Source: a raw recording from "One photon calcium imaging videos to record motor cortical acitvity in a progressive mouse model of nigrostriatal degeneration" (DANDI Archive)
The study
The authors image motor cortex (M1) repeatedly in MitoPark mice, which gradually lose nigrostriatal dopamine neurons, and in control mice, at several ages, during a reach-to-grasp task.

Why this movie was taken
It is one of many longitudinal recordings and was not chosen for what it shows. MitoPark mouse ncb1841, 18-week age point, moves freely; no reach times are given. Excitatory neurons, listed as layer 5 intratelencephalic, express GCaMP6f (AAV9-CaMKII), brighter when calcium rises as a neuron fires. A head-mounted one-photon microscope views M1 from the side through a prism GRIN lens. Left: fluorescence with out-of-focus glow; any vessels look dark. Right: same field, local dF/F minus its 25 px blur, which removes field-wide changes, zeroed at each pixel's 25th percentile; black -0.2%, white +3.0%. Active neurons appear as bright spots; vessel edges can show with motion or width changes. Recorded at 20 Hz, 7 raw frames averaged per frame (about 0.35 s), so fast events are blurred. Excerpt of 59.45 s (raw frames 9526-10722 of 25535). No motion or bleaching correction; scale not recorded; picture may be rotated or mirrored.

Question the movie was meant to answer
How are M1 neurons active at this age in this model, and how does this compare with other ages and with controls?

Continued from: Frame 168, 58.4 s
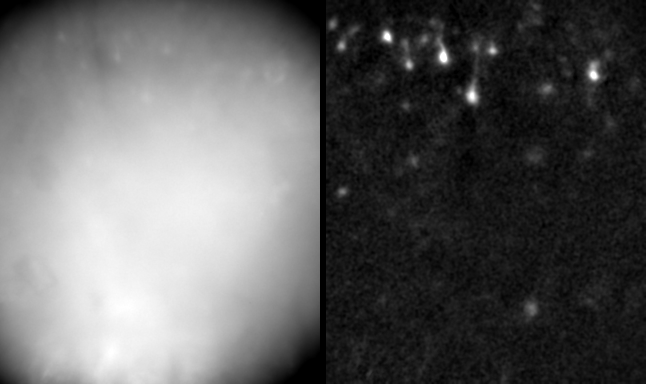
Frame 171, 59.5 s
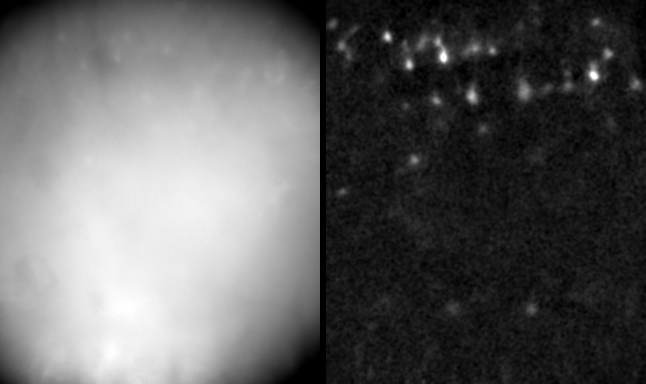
Firing is spreading again as the excerpt ends, but some strong cells are already tapering. The bright soma at the upper group's lower border dims over about a second, and its thin process shrinks to a stub before the soma fades. This supports the apical dendrite reading and fits faster calcium clearance in a thin branch. The other leading soma and the strong spot of the surged pair stay bright, so probably keep firing.

From 58.8 s a broad, probably defocused soma builds along that border as a neighbour dims. By 59.1 s a compact cell and others toward the side edge join. Deeper, one cell strengthens, a soft one fades, and another appears beside the persistent distant cell. Streaking is weak and established somata hold position, supporting real, staggered recruitment.

Across this minute, shifting subsets fire, with some cells re-recruited. Whether dopamine loss shapes that pattern needs comparison with controls and other ages.

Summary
Layer 5 intratelencephalic neurons integrate cortical and thalamic input and project within cortex and to striatum. Spikes admit calcium, GCaMP6f brightens, and clearance dims it, so each soma tracks recent firing, though the brightest signals here fade over seconds, through tapering firing, slow clearance or both. Firing was sparse and kept changing hands. Two cells led at 0.0 s, already fading, and a third plateaued until about 5 s, then faded until about 15 s. Activity spread into the depth around 20.3-21.3 s, then narrowed by 23.8 s. After a lull near 25.5 s, a new group formed at 26.2 s, and recruitment widened from 35 s to its broadest at 37-39.5 s. It sank at 42.7-44.1 s, restarted, widened at 51.8-52.1 s and halved by 53.5 s. It stayed low until about 55.3 s, then climbed. By 58.4 s a few strong cells showed probable apical dendrites, and firing was spreading again at 59.5 s. Staggered onsets, and swings in the number of active cells slightly larger than independent timing predicts, suggest loosely shared input rather than synchronous volleys. Motion may contribute, and neither input nor behaviour is visible.

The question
The movie answers this partly. It shows that, in this mouse at 18 weeks, many M1 neurons still produce calcium transients, from about a second to many seconds long, in shifting groups of roughly 3-20% of the sites that light at some point. About half of those sites are active more than once. The sparse start (0.0 s), the scattered upper and deeper groups (37.1 and 50.4 s) and the renewed spread (59.5 s) show this best. One minute from a control mouse at 18 weeks and one from this mouse at 14 weeks show similarly sparse, shifting and recurring activity, also with fades of a second or more, so none of these features alone marks dopamine loss. One clip each, with different fields and motion, cannot show whether activity is reduced, excessive or abnormally coordinated, and there is no dopamine measure or reach time. Averaging, defocus, display saturation and uncorrected motion (19.2 s) also limit rates and synchrony. The comparison itself is not answered.

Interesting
1. Several sites recur. A soft deep cell is active at 37.1, 50.4 and 59.5 s; a compact deep cell fires near 28.0, 31.8, 35.7 and 45.8 s; a deep cell at the side edge fires near 37.1, 45.8, 52.5 and 57.0 s; and the upper pair active in the first 15 s returns by 50.4 s. These neurons may belong to repeatedly recruited ensembles. Recurrence is fairly certain, shared membership is not. Motion-corrected cell tracking, shuffled-timing controls and reach alignment would test it.

2. Thin processes run roughly parallel from bright somata at 58.4 s. By 59.5 s the far part of one has lost about two thirds of its signal and its soma about one third. This could be backpropagating spikes with faster dendritic clearance; slower somatic than dendritic kinetics are reported in layer 5 cells elsewhere (PMC6974354). Dendritic calcium spikes are an alternative. I am moderately confident of dendrites, less so of mechanism. A similar-looking process at 38.8-41.3 s tracked tissue displacement and is not evidence. Faster two-photon imaging with sparse labelling and somatic recording would test it.

3. Sharp active somata crowd one end, while the most fluorescent depth shows few. This may reflect a layer or cell-type difference, or simply scatter, focus and high baseline hiding cells. The pattern is clear, its cause is not. Histology registered to the prism face, plus refocusing, would separate these.

